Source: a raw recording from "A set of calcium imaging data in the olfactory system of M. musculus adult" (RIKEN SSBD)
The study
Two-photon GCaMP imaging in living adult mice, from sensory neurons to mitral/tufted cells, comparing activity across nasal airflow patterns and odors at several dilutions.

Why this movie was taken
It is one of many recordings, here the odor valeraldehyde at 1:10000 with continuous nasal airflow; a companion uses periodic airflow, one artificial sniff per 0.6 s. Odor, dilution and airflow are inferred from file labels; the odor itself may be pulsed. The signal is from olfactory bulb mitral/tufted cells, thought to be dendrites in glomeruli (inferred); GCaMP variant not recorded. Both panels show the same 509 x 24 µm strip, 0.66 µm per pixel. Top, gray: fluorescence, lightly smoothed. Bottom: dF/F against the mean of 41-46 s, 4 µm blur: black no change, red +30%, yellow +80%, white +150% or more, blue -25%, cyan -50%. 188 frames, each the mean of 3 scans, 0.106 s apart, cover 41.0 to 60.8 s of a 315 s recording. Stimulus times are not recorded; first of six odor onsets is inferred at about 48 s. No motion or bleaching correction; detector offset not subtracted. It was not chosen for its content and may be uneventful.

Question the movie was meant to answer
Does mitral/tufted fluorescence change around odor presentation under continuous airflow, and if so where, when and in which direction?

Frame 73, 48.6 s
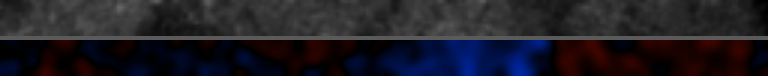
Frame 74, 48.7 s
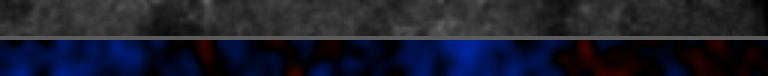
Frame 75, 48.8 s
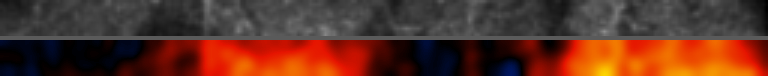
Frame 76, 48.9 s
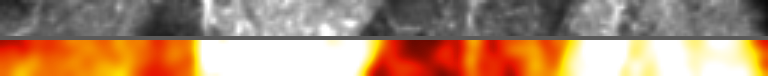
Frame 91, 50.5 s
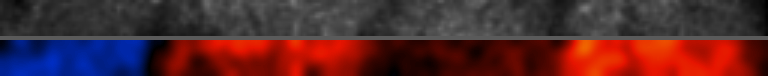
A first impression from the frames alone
The odor response has two waves about 0.6 s apart although airflow is continuous. Seen: peaks at 49.0-49.1 and 49.6-49.7 s with a shared trough at 49.4 s, then shutdown. Groups of very different strength share the trough. Background: 0.6 s is the artificial sniff period of the companion, but no sniff should occur here. The separate pre-odor swings give no sign of a common 0.6 s rhythm. Inference: residual flow modulation that matters only when odor is present, odor delivery in two puffs, the animal's own breathing, or a bulb-wide inhibitory cycle triggered by strong input.

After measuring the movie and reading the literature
Double odor peak probably reflects two odor puffs
In a mouse smelling valeraldehyde under steady nasal airflow, smell-relay cells brightened in two waves about 0.57 seconds apart in the one odor presentation available, and the one companion recording with pulsed airflow shows nearly the same double wave, so two odor puffs are a likelier, though untested, cause than a rhythm made by the brain.

What cannot be tested comes first. No odor, valve, flow or breathing record was supplied, nor the other five onsets, so the cause is inferred from one presentation per airflow condition.

The two waves themselves are seen. Under continuous airflow the mitral/tufted signal peaks at 49.09-49.16 s, dips at 49.38-49.42 s and peaks again at 49.68-49.74 s. The dip exceeds anything outside the odor in 30 of 32 tiles along the strip and in three of four groups. The weakest group, C, fails that test (0.26 against 0.27); it shares the timing only. Tissue motion is zero in all 13 odor frames, by a search that recovers a test shift. Averaging three scans hardly alters a slow wave, although a fast rhythm near 8 or 11 Hz could in principle alias weakly; the raw scans are not available.

The useful comparison is the companion with one artificial sniff per 0.6 s. There a 0.5995 s rhythm runs throughout, while in the continuous movie it is about 17 times smaller before odor. Yet the odor response is nearly the same curve: correlations are 0.96-0.99 after a 0.12-0.13 s shift, and 0.98-0.99 in all four groups even after the common hump is removed. Neither movie has a third rise above its own noise. The likeliest account is that odor was puffed twice, about 0.6 s apart, in both conditions, which would separate odor from airflow.

Several measurements fit poorly. In the periodic movie group B's interval is 0.50 s, and A and C do not decay equally after the two peaks. A model of one wave plus its copy leaves residuals in C and fails late. I first read a small third peak in periodic D as a further sniff carrying leftover odor; it is within that movie's ordinary sniff swings and is withdrawn.

Airflow pulsing together with the odor valve remains possible. Residual flow ripple would have to be far more effective than its size suggests. An inhibitory rhythm within the bulb would have to copy the companion by chance.

The nearest paper opened, PMC9145232, shows mouse mitral/tufted cells coupling to odor pulses at 2 Hz with total airflow held constant. Their glomerular calcium follows odor fluctuations (PMC8127944), and steady odorless air evokes no slow rhythm in the rat bulb (PMC3027679). If two puffs is right, little is left as new. The presumed source, Iwata and colleagues 2017, was not readable; its Methods would probably settle the matter.

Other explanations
1. Airflow becomes pulsatile during odor delivery, for example by valve switching (about 11%). FOR: same timing. AGAINST: plain sniff modulation in the periodic movie is only 0.17-0.25, but odor dips are 1.25-1.64 in A, B, D, so odor input would be gated too. Not excluded.
2. Residual flow modulation throughout, visible only with odor (about 5%). AGAINST: 17 times smaller than in periodic airflow before odor, yet odor dips are similarly deep: A trough/peak 0.19 v 0.13; in D the dip is shallower (0.65 v 0.45). The small third peak in periodic D (50.15 s, rise 0.60) does not exceed that movie's sniff swings (0.63), so it is not evidence.
3. The mouse's own breathing (about 2%). AGAINST: no coherent rhythm before odor in the continuous movie. No respiration trace.
4. Odor-triggered bulb-wide inhibitory or theta cycle (about 3%). FOR: shared trough across groups; A undershoots to -0.30. AGAINST: must coincidentally match the companion in interval, peak sizes and cutoff. The undershoot alone does not show a rhythm.
5. Motion, clipping, duplicate frames, averaging or display (about 1%): checks in checks.

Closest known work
NEAREST: PMC9145232 (opened in passages). Same: mouse mitral/tufted cells couple to odor pulsed at 2 and 20 Hz while blank valves hold total airflow constant. Differs: electrophysiology, natural breathing, measured odor. Left as new if two puffs is right: nothing beyond another odor and a calcium readout.
PMC8127944 (opened in passages). Same: GCaMP6f in mitral/tufted dendrites in glomeruli; part of the signal follows odor concentration. Differs: natural plumes, wide-field imaging, measured odor.
PMC3027679 (opened in passages). Same: nasal airflow uncoupled from breathing; steady airflow never evoked a slow bulb rhythm in 27 trials in three rats. Differs: rat LFP, odorless air.
PMC3432043 (opened in passages). Cites earlier work that slow patterning is absent during continuous odor stimulation or without air stimulation. Differs: rat electrophysiology, freely breathing.
PMC7378796 (opened in passages). Sniff locking in GCaMP6f; respiration-driven, not pulsed odor.
PMC13330860 (opened in passages). Sniff-aligned theta in human bulb; a lead for rival 4, not shown under steady flow.
PMC13304163 (not opened; search abstract only). Discrete odor pulses in mice, phase-dependent on breathing.

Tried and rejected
A hidden 0.6 s rhythm in the continuous movie: none, while the same measurement finds it in the periodic movie. Whole-frame registration failed during the response (jumps of about 200 px) and was replaced by a bounded search with a positive control. Group C did not pass the dip test, nor did tiles 18 and 20. A third wave in periodic D, used as evidence in the first draft, is within ordinary sniff swings and was withdrawn. The one-wave-plus-copy model is poor in C and beyond about 1.3 s.

